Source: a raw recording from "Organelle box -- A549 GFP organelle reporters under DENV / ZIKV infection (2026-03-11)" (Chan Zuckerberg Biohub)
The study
Live A549 human lung adenocarcinoma cells, each well carrying one GFP-tagged organelle marker, were imaged in 3D every 6 h on a spinning-disk confocal, either uninfected (two replicate wells) or infected with dengue or Zika virus.

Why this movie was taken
It is one of many fields in a systematic collection and was not chosen for what it shows. This field is from Zika well D2 (9 fields with this marker); uninfected wells A2 and B2 and dengue well C2 share its layout and fixed contrast. Left: GFP-tagged LAMP1, a lysosome marker, as a maximum projection that may not span the cells' whole depth, gamma 0.7; the brightest parts can saturate. Right: label-free phase, one plane, reconstructed from brightfield. Four frames, at 0, 6, 12 and 18 h after the first; filming began a few hours after virus was added, dose not given. 0.353 µm per pixel. No channel reports which cells are infected. Cells can move, divide or detach unseen between frames. Bleaching, drift and focus are uncorrected, and fields of one well may overlap.

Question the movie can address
In a well given Zika virus, do the LAMP1 signal, its distribution, or the cells' shape and number change over 18 h, and do they differ from uninfected wells?

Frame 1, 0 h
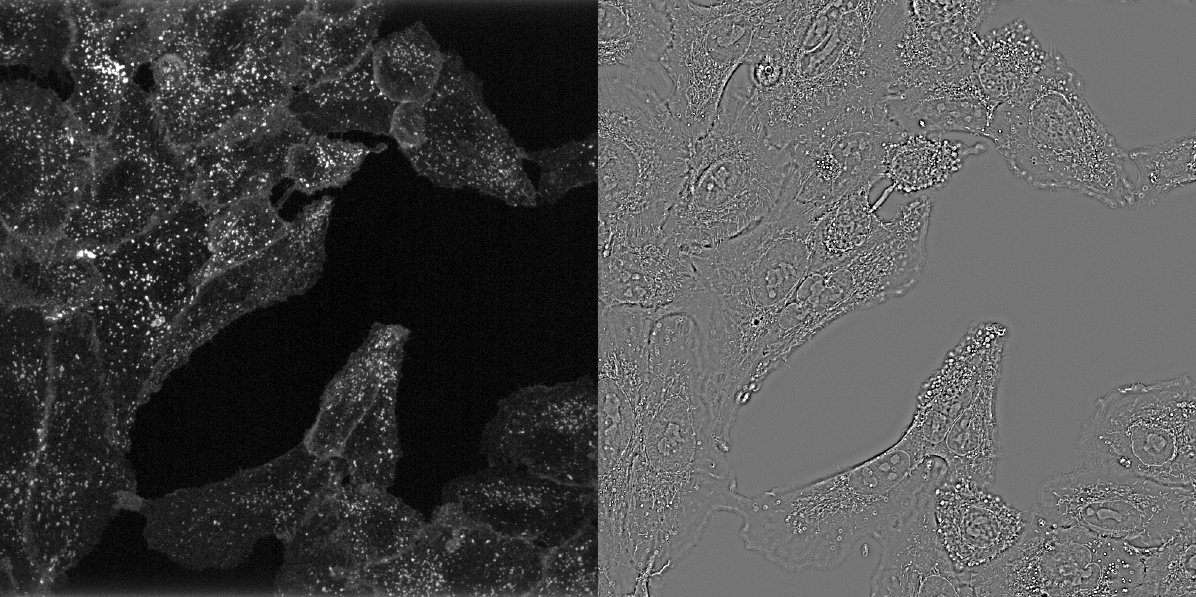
These A549 cells are lung epithelial tumour cells, here forming a spread, partly connected sheet around a large cell-free gap. LAMP1 is a heavily glycosylated protein of the lysosomal membrane. After the Golgi, some reaches lysosomes directly and some passes through the plasma membrane and is endocytosed. The tagged protein fits that itinerary: discrete puncta, probably lysosomes and late endosomes, fill the cytoplasm and largely spare the nuclei, while a fainter signal follows cell borders and the free edges, probably surface LAMP1. Kinesin and dynein normally spread these organelles outward or gather them near the nucleus. Here most cells keep them dispersed, with denser clusters in a few, including a tapered pair of cells at the gap, each with its own nucleus and a LAMP1-marked border between them.

From other work, Zika virus enters by endocytosis, needs acidic endosomes in A549 cells [PMC6630673] and replicates on remodelled ER, so it meets this pathway early and could later alter lysosome number, position or degradation. A few hours after virus addition, the sheet looks largely intact: most cells are flat, with clear nuclei and nucleoli in phase. Several are more compact and densely granular. Two of these, beside the gap, are joined by a short thick strand; they may be daughters still linked after division, or neighbours partly pulled apart. A refractile sphere about 11 µm wide lies on the sheet, probably a dying cell or a remnant. Recent division, crowding, stress or ordinary variation could explain these cells as well as infection, and this frame alone cannot show a viral effect.

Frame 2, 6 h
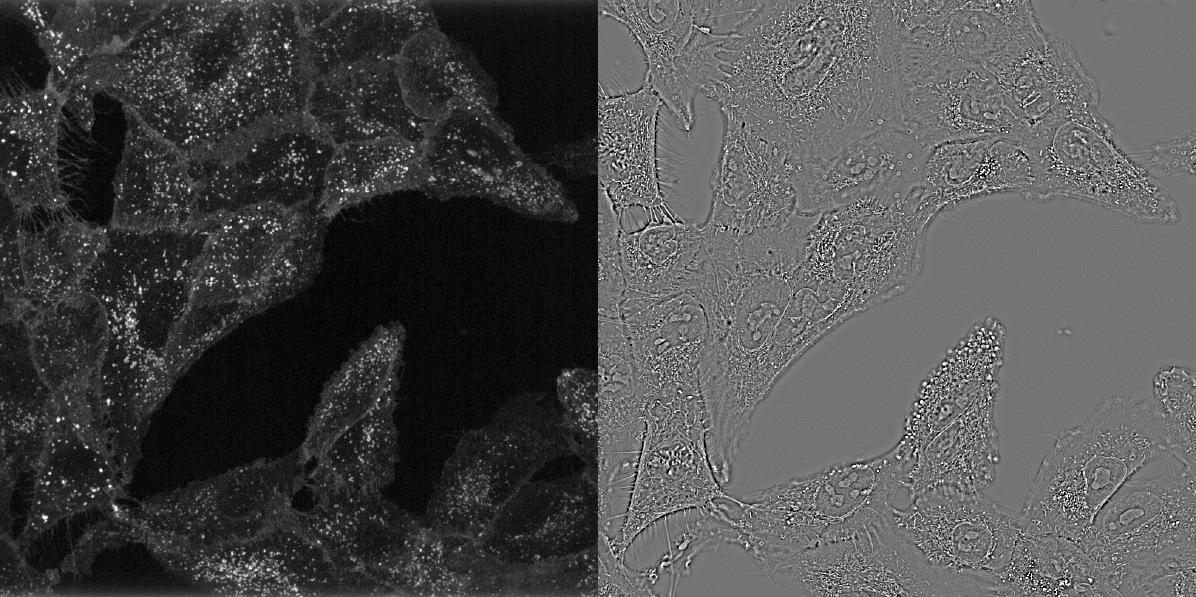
Two cells on the side away from the large gap have entered mitosis, and the sheet is remodelling around them. Their chromosomes have condensed into short rods in phase; the one lying wholly inside the field has no nuclear outline and is probably in prometaphase. Their margins have drawn in, with new openings beside them and fringes of fine threads that carry LAMP1 and match lines in phase. These are probably mitotic retraction fibres, membrane left anchored to the substrate: in other work, cells entering mitosis disassemble focal adhesions, retract their margins and stay tethered by such fibres [PMC9106588]. LAMP1 on the threads supports a surface pool of the tagged protein. Cells are therefore still cycling in this virus-treated well, though whether these two are infected is unknown.

Elsewhere cells have shifted and changed neighbours. Along the large gap, the strand-linked compact cells are no longer recognisable and flatter cells form a smoother edge; they may have respread or moved, so their earlier shape need not mean damage. The tapered pair remains, its outer cell still compact and granular.

LAMP1 puncta remain abundant and mostly dispersed. In one large cell bordering the gap, probably the same one as before, they have gathered beside the nucleus, perhaps through more dynein transport. Its few ring-like, enlarged vesicles resemble those present at 0 h. Motility and ordinary lysosome repositioning could explain these changes without infection.

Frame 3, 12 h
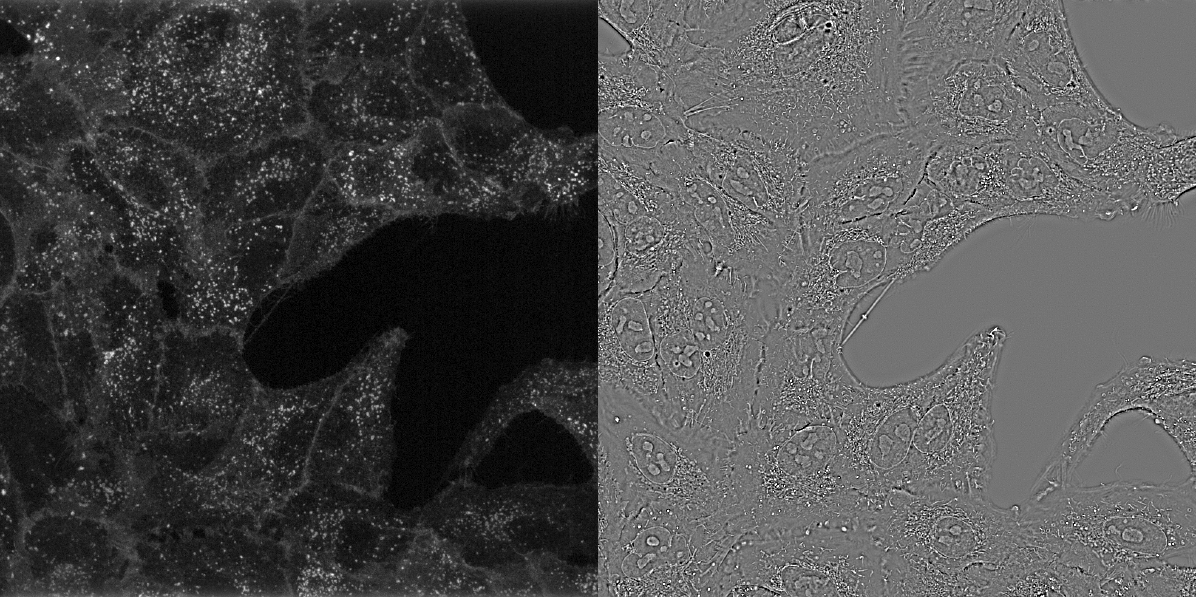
The sheet is spreading and closing up rather than coming apart. The cell-free share of the field falls from about 36% to 29%: cells have advanced into the large gap from its inner end, and the openings around the two mitotic cells are now mostly occupied, probably in part by their daughters spreading again. More nuclei share the field, roughly 31 against 27 at the start, and several lie in close pairs, which fits division, though migration may add to it; no cell is in mitosis in this frame. On the far side of the large gap, a cell arches around a new opening. Fine LAMP1-bearing strands span the gap's concave end. The thickest is straight, about 30 µm long, with a small central knob in phase; it could be a stretched bridge between daughter cells with its midbody, or a membrane tether left as an edge drew back.

The tapered pair beside the gap has flattened and joined the sheet, which argues against progressive damage there.

LAMP1 puncta remain plentiful, clustered beside nuclei in some cells and scattered in others. Very bright ones are fewer; uninfected wells dim similarly, so bleaching or flattening is a likelier cause than a virus-specific loss of lysosomes. A few small phase-dark bodies now lie beside the lobed nucleus of one very large cell. Nothing here specifically indicates infection, though infected cells could still look like this.

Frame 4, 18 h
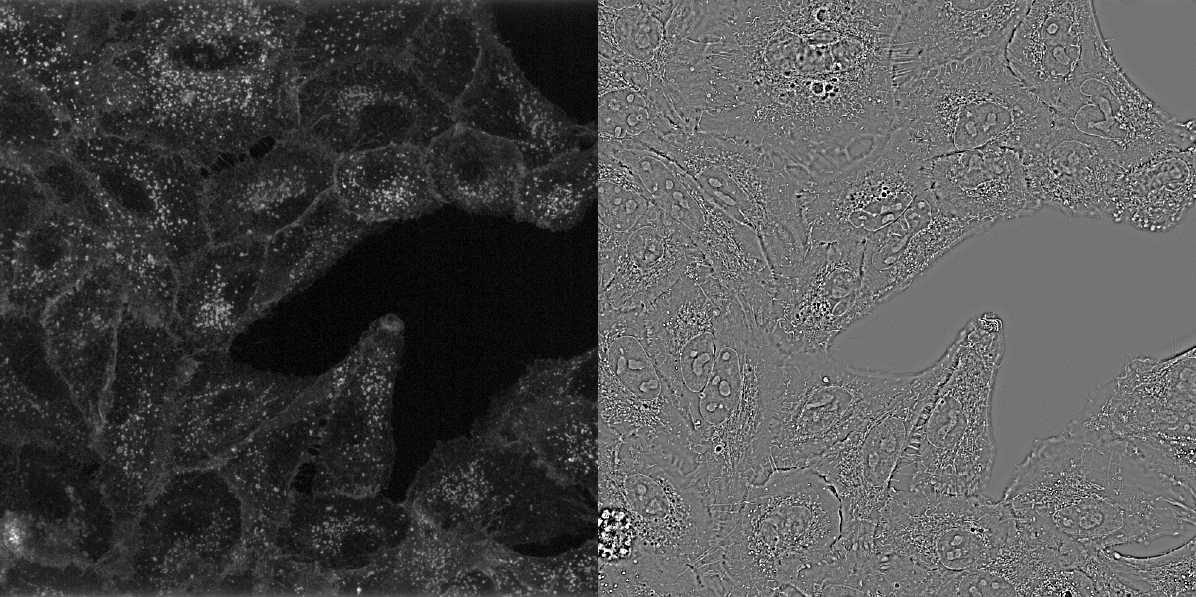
The sheet keeps closing, but several cells are now changing inside. Flat cells with ruffled edges have largely filled the arched opening beside the large gap. Slits crossed by fine strands have opened between some neighbours, including the tapered pair, probably where adherent membranes are pulled by moving cells.

In the cell at the gap's inner end, probably the one that began gathering them at 6 h, LAMP1 organelles now form a tight cluster beside the nucleus. The very large cell with a lobed nucleus, away from the gap, has also lost LAMP1 from its periphery relative to the zone around the nucleus. Round, phase-dark bodies lie near the nucleus in both, and in another cell by the gap. In the very large cell they have multiplied and grown since 12 h, the biggest about 3 to 4 µm across, and show no LAMP1 rim, which weakens, without excluding, swollen lysosomes. Lipid droplets or ER-derived vacuoles remain possible. In other work Zika causes ER-derived vacuolation [PMC6971992] and gathers its replication vesicles on one side of the nucleus in A549 cells [PMC13288479], but nothing here identifies the bodies or shows virus.

Elsewhere puncta stay scattered and look dimmer, as they do in uninfected wells. A rounded, coarsely granular body with bright, blurred LAMP1 has appeared at the field's edge, probably a dying cell or its remains. Infection status is unknown, so these late changes cannot be assigned to Zika.

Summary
These A549 cells deliver LAMP1 to lysosomes and late endosomes, partly by way of the plasma membrane, while moving and dividing as a loose epithelial sheet. At 0 h, LAMP1 puncta fill most of the cytoplasm, a fainter probable surface pool outlines cell borders, and several cells are compact and granular. By 6 h two cells have condensed chromosomes and drawn-in margins, with LAMP1-bearing retraction fibres across the openings beside them. By 12 h those openings are mostly occupied, cells have advanced into the inner end of the large gap, more nuclei share the field, and the compact tapered pair has flattened. By 18 h the sheet has filled further, and a few cells gather LAMP1 organelles near the nucleus; three have round, phase-dark bodies there, first seen in one of them at 12 h. Many puncta look dimmer. One coarsely granular, rounded body at the field's edge is probably a dying cell or its remains. Most cells remain spread and attached, so the sheet shows no widespread cell death.

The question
The movie answers partly whether cells change, but not whether Zika causes it. Cell shape and arrangement change clearly: compact cells flatten, and the cell-free share of the field falls from about 38% to 26% over 18 h. Nuclei rise from roughly 27 to 31 by 12 h; division contributes, since mitoses are seen, but migration may too. LAMP1 stays punctate throughout; perinuclear gathering appears in one large cell by 6 h and is strongest in a few cells at 18 h. Compared with three fields from two uninfected wells, most of this is not distinctive: those cells also spread and fill space, show strands, compact cells and perinuclear LAMP1 clusters, and lose 24 to 37% of bright-punctum intensity, overlapping the 26 to 40% in three Zika fields, this one included. Bleaching or flattening is therefore the simplest cause of dimming. Clusters of large phase-dark bodies at 18 h, seen here and in one cell of another Zika field, were not found in the uninfected fields at 12 or 18 h, where only small or isolated ones occur. That is a lead, not a result: one Zika well, few cells and unknown infection status.

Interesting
1. Round, phase-dark bodies multiply near the nucleus in three cells at 18 h, two of them with gathered LAMP1 organelles. In the largest cell they begin at 12 h and carry no LAMP1 rim, so swollen lysosomes are less likely there than lipid droplets or ER-derived vacuoles, though phase is one plane and LAMP1 a projection. Their presence is fairly certain, their identity is not. ER, lipid and lysosome labels, followed by Zika envelope staining, would test identity and link to infection.

2. Threads fringing two mitotic cells at 6 h carry LAMP1. They are probably mitotic retraction fibres carrying surface LAMP1, fairly sure. A straight strand with a central knob at 12 h may be a stretched bridge between daughters, a guess; a similar knobbed strand occurs in an uninfected well. Antibody to LAMP1's luminal domain on unpermeabilised cells would show surface exposure; minute-scale imaging with a chromatin and a midbody marker would show how each forms. Overexpression could exaggerate this pool, so endogenous LAMP1 should be compared.

3. A tapered point persists within several micrometres of the same place beside the gap through 18 h, while the two cells behind it flatten. Its persistence is clear; a stable adhesion holding the tip is a guess. Imaging paxillin and actin, then inhibiting myosin II, would test whether adhesion and tension maintain it.

